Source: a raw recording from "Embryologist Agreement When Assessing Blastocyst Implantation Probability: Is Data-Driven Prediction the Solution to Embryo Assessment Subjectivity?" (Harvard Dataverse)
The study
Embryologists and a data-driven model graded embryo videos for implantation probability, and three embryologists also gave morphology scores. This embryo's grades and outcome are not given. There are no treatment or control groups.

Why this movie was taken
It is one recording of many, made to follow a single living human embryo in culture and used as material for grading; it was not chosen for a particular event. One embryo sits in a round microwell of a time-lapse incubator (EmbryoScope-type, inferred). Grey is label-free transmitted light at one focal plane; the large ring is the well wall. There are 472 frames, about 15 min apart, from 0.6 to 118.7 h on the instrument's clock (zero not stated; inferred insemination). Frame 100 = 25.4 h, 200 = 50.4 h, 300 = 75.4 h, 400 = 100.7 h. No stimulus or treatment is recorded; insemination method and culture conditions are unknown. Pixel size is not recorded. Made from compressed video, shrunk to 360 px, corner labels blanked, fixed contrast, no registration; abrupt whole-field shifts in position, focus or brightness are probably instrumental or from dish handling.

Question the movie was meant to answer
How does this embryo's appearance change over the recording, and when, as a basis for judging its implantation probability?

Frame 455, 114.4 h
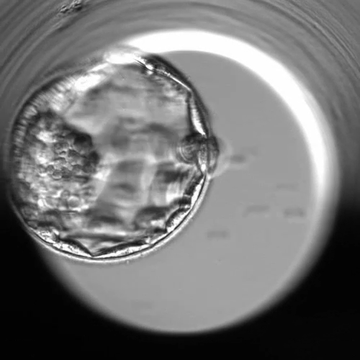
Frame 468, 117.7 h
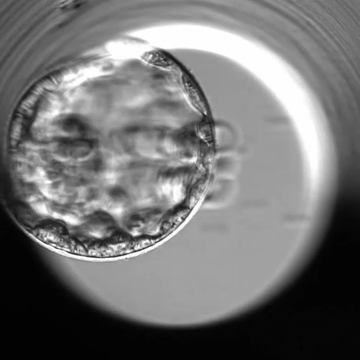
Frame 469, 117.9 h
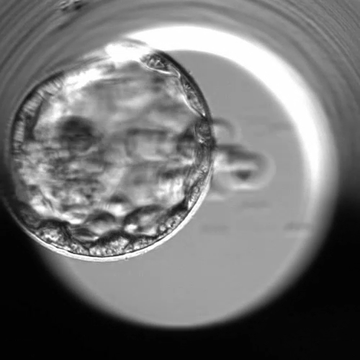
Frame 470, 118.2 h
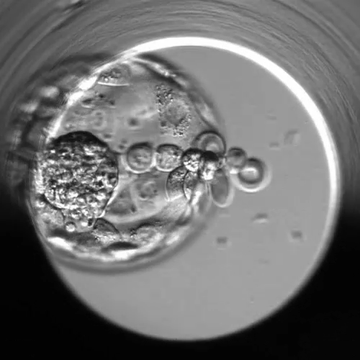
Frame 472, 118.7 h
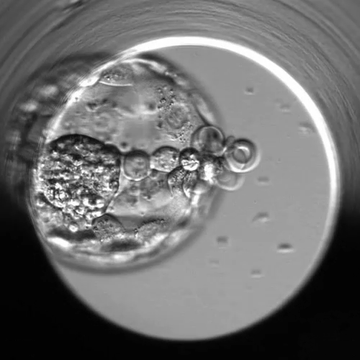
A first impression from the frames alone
A bead-like row of cells links the ICM toward the hatching site. Seen: blurred rounded shapes lie between the ICM and the exit from about 115.7 h. After the refocus at 118.2 h they resolve into rounded cells in single file, ending in a granular cluster at the exit. A short strand joins the nearest cell to the ICM. By 118.7 h that cell touches an extended corner of the ICM, while its neighbours hardly move. Known: cytoplasmic strings can join human ICM and mural trophectoderm, but they are thin threads, not files of whole cells. Inference: the row could be cells left along a former string or bridge, cells being drawn toward a leak, loose dying cells, or domed trophectoderm seen face-on. The last is simplest, because flat trophectoderm cells are in focus in the same plane. The alignment with the exit is what the background does not explain.

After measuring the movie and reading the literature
Row of rounded cells near hatching site
In the last three frames of one film, two rounded cells and a smaller granular one form a short row between a human embryo's inner cell mass and the place where cells leave its shell, but a single focus level cannot show whether they lie on the wall or bridge the cavity.

The test that would settle this, a focal stack, is not in the file, so the position and identity of these cells are untested.

What is seen: a human blastocyst is losing rounded cells through a breach in its zona. When the instrument refocuses at 118.2 h, two rounded cells and a smaller granular one appear between the inner cell mass (ICM) and the breach. This is one row in one embryo of four viewed, resolved in three frames. The row strays 1.7 to 3.2 pixels rms from a line, on four hand-placed points. The cell nearest the ICM moves about 8 pixels in half an hour; the other two move 2, no more than wall landmarks. The ICM edge advances about 6 pixels and meets the first cell in projection.

Before the refocus there are only blurred bands, which a template cannot tell from plain wall. The breach enters view in one step between frames 454 and 455, as the embryo shifts. The row's age and origin are unknown.

Where it lies is only partly constrained. At the refocus the row sharpens while the equatorial outline blurs, so it is off the equator. Flat nucleated wall cells can be read by eye in the same frames. But measured sharpness goes against tying it to the wall: the row sharpens like the ICM and outer blebs, and flat-wall patches hardly change. Lateral shift did not help, because the well ring shifts too.

My inference, about 60%, is rounded trophectoderm or excluded cells at the wall near the hole. This embryo carried fragments at its margin from 27 h, but none was tracked into the row. Loose cavity cells (20%) remain possible: the ICM bore round buds earlier, and my attempt to compare their sizes failed. Extruded cells in overlap and a former string get about 10% each. No clear thread was seen across the cavity in sampled frames 400-446, which one focal plane could miss. Projection alone could have produced both the alignment and the contact; compression could have produced the faint strand.

None of three other movies has such a row, though none has the same focal view. The record says nothing of it, and the paper could not be found. The nearest paper opened, PMC10366360, describes vesicle-like bodies on thin strings; hidden perivitelline cells visible at hatching are known in cattle (PMC7813684). Only the arrangement is new. It is most likely an unusual view of ordinary hatching.

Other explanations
(a) Loose or dying cells in the cavity, about 20%. FOR: small round buds on the ICM's cavity face at 444-454; cell 1 mobile. AGAINST: no bud was followed across the 454-455 jump. Buds look smaller by eye, but the sizing test failed.
(b) Extruded cells outside the zona, overlapping in projection, about 10%. FOR: same rim look as the outer blebs and similar sharpening. AGAINST: two of the three row cells barely move while the outer blebs rearrange.
(c) Cells on a former string or bridge, or cells drawn toward a leak, about 10%. FOR: faint strand, final contact at the ICM, both compatible with the first reader. AGAINST: no clear thread across the cavity in every second frame from 400 to 446, though one focal plane can miss it; TKSL_1480 shows what a string looks like in focus.
(d) Focus, compression or resizing artefact: rejected for the cells in 470-472 (three frames agree); not excluded for the 455-469 bands or the thin strand.

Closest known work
NEAREST: PMC10366360 (opened at passages): human cytoplasmic strings of variable thickness, with vesicle-like bodies moving both ways. Same: bead-like bodies between ICM and wall. Differs: vesicles on a thread, not cell-sized bodies in a row near an exit.
PMC9366165 (opened at passages): strings between ICM and mural trophectoderm, classed by number. Same: ICM-to-wall link in time-lapse. Differs: threads, no exit in the passages read.
PMC7813684 (opened at passages): bovine; over 42% of expanded blastocysts hide cells or fragments in the perivitelline space, visible at hatching. Same: rounded cells by the zona at hatching. Differs: bovine, no row.
PMC13059644 (opened at passages): ICM/trophectoderm fragmentation in human time-lapse. Same: fragmented bodies. Differs: no row in the passages read.
PMC8356461 (abstract opening only): human blastocysts expel cells/debris within the zona.
LEFT AS NEW: only the arrangement, one short row pointing at the exit in one embryo. No paper on it was found in ten searches of openly licensed titles and abstracts.

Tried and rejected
Back-dating with a blurred template: not specific. Refocus shift as a depth gauge: row (-12,-6), flat wall (-11 to -12, -3 to -7), but the well ring shifts (-12,-8) too, so uninformative. Sharpness as a depth test: off-equator is supported, but flat-wall patches do not sharpen with the row. Automatic circles: many false hits and failed outright for bud-versus-row size. Limb circle fits: unstable, R 67-107, so no collapse or depth estimate. Kymograph: only shows the position and focus jumps.
Corrected since the first version: ICM edge advance is about 6 px at one height, not 10-12; wall placement lowered from 70% to 60%.

